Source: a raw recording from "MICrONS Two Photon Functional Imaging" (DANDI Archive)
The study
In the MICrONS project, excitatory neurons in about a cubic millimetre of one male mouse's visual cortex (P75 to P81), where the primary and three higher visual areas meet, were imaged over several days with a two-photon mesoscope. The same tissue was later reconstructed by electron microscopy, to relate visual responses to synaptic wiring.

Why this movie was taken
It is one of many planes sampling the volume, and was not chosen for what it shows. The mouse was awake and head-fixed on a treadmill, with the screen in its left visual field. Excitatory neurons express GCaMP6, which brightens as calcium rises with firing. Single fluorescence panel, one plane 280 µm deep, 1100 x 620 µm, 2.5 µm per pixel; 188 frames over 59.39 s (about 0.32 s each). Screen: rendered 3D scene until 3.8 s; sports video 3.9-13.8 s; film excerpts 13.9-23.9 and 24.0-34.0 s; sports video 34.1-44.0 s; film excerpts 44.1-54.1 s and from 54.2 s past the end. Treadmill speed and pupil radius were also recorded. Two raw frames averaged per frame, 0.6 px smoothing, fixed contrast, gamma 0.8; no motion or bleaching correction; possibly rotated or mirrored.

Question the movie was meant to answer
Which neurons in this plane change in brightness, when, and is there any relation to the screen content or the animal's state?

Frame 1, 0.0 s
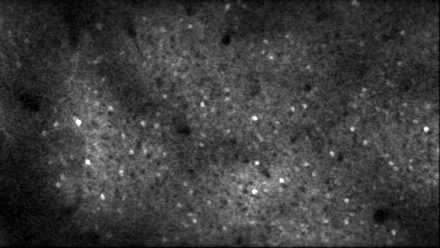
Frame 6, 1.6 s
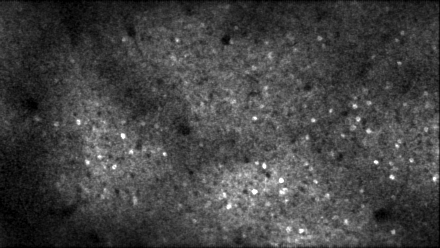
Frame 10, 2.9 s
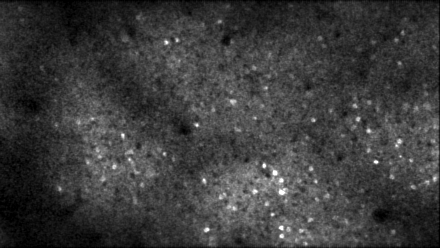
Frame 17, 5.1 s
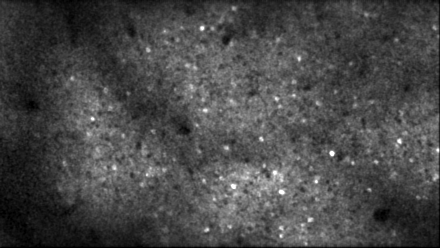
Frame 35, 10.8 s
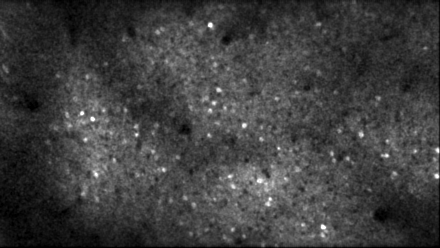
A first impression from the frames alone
One pyramidal cell is strongly active at the start and again from 41.9 s, both times near the widest pupil. A soma at a matching position is bright at 0.0-3.2 s and again at 41.9-45.7 s. It is inconspicuous in the sampled frames from 5.1 to 40.7 s, when neighbours around the gap come and go. The two episodes fall in different clips, a rendered scene and then late sports video running into film, but both fall at the recording's two pupil maxima. It stays silent while the pupil widens at 32-40 s and joins only near the peak, so it may follow high arousal past a threshold, or gaze. Pooled neuropil shows the opposite relation, so a cell with a positive state preference would matter. With two episodes, chance remains a serious explanation.

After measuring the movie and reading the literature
One visual-cortex cell's pupil match is probably coincidence
One visual-cortex neuron brightens most strongly twice while the mouse's pupil is wide, but one of its three bursts comes when the pupil is near its narrowest, and the match to pupil size is no better than chance among the 700 cells measured.

First, what could not be run: gaze, frame-rate pupil, screen luminance, clip repeats and the rest of the scan were not supplied. The cause of any burst is therefore untested, and everything here concerns one cell in one minute.

The cell is real. At x=281, y=180 px one soma is bright from the first frame to about 5 s and again from 41.6 s. The footprints correlate at 0.98, centroids agree within 0.1 px, and the tissue moves by at most 0.2 px. Both episodes lie in the two pupil maxima, and the cell is active in 55% of wide-pupil frames against 7% of narrow ones. That much favours the first reader.

But one of its three bursts was missed. It starts abruptly at 21.6 s, lasts about 2.5 s, has the same footprint (r 0.86-0.88) and falls at the pupil minimum. It is smaller than the other two, whose peaks are clipped by the display. The cell is also flat through 36-41.3 s, while the pupil is already wide. A rule of firing only at high arousal fails on both counts; a looser bias is not excluded.

The looser bias does not stand out from chance. The cell ranks 7th of 700 for wide-pupil activity, with its own circular-shift p at 0.07, and 94% of shifts supply at least one cell as good. Its 3-s correlation, r=0.56 (shift p 0.05, uncorrected), is matched or beaten by 17 cells including itself, inside the shifted range of 5-56. No excess of positive-pupil cells appears in 0 of 6 movies, whereas the opposite coupling exceeds every shift in 4 of 6.

Against me, 10 cells were active in both wide windows where 4.6 were expected. The p of 0.011 is about 0.15 after the 14 windows tried, and 3 of 42 joint shifts do as well. Eight of the ten never started a transient at narrow pupil, but this cell did.

The second burst belongs to a wider event: 52 of 700 cells begin a transient between 41.2 and 43.3 s after nearly two seconds with almost none. A scene, luminance, gaze or state change could do that; I cannot say which.

Averaging and smoothing could not create the bursts. Excerpting could create the match, since the minute contains only two pupil maxima.

The source paper, in the passages searched, treats pupil as a covariate. Mixed-sign pupil coupling of single elements is published for retinal boutons (PMC7427318) and pupil-dynamics coupling for thalamus (PMC11093384). Nothing new is demonstrated: this is most likely a sparsely active pyramidal cell.

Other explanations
1. High-arousal threshold cell (about 5%). For: largest bursts at wide pupil, 55% v 7% active. Against: 1 of 3 bursts near the pupil minimum; silence at 36-41.3 s; selection-corrected null.
2. Plane-wide reactivation at 41.3-42.6 s, after a scene, luminance or state change, releases many cells including this one. Seen: 52 of 700 cells. Not seen: its cause. This is compatible with the main explanation as trigger of episode 2 (about 55%) and could itself be state-related. Needs frame luminance and frame-rate pupil, neither supplied.
3. Gaze or saccade (about 10%, untested): no eye position.
4. Two somata or neuropil bleed (under 2%): centroid and footprint match; ring subtraction keeps the bursts.
5. Motion, focus or splice artefact (under 2%): shifts at most 0.2 px, abrupt rise and slow decay, independent neighbours. Slow z drift was not directly measured.
6. Processing: averaging two frames and 0.6 px smoothing cannot create bursts of 2-6 s. Clipping flattens the two big peaks only. The one-minute excerpt can create the pupil match: it holds only two pupil maxima and cuts off the first onset.

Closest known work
Nearest opened: PMC7427318 (passages), Arousal Modulates Retinal Output. 41% of mouse retinal boutons correlate with pupil size by shift test, 23% positive and 18% negative. Same: mixed-sign pupil coupling of single elements, shift tests. Differs: retina and colliculus, long recordings. What is left as new here: nothing demonstrated.
PMC11093384 (opened, passages), mouse dLGN spiking coupled to pupil dynamics at several timescales; increases during dilation can occur at constricted or dilated pupil; notes luminance may move the pupil during movies. Differs: thalamus.
PMC12334691 (opened, passages): light-reflex constriction drives retinal and V1 layer 2/3 responses; a possible confound near reactivation. Differs: flashes.
PMC5883328 (abstract only): arousal effects on mouse V1 by voltage imaging, population level.
PMC7018721 (abstract only): natural images sparsely activate V1 neurons; supports the ordinary explanation.
PMC8853659 (opened): human MEG, loosely relevant.
I did not find or open a paper on positive and negative pupil coupling of single V1 pyramidal cells.

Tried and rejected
Different somata (rejected). Drift (rejected). A fourth event at 59 s (rejected: footprint r 0.54). Excess of positive-pupil cells: main movie 32 of 700 with r>0.5, shifted counts 11-86. Second segmentation, 600 peaks per movie (main, 226, 238, 222, 229, 230): r>0.5 counts 31, 6, 16, 20, 38, 25; shifted medians 48, 10, 21, 34, 60, 25. Positive control, r<-0.5: 70, 12, 70, 211, 98, 90 against shifted maxima 57, 69, 28, 122, 106, 33. So the opposite coupling exceeds every shift in 4 of 6 movies; it does not in rec_15988229 (98 v 106) or the flat-pupil rec_15988226. Finding the cell in the session-9 plane failed. Missing and not possible here: frame-rate pupil, gaze, screen luminance, repeated clips, full scan, EM match.

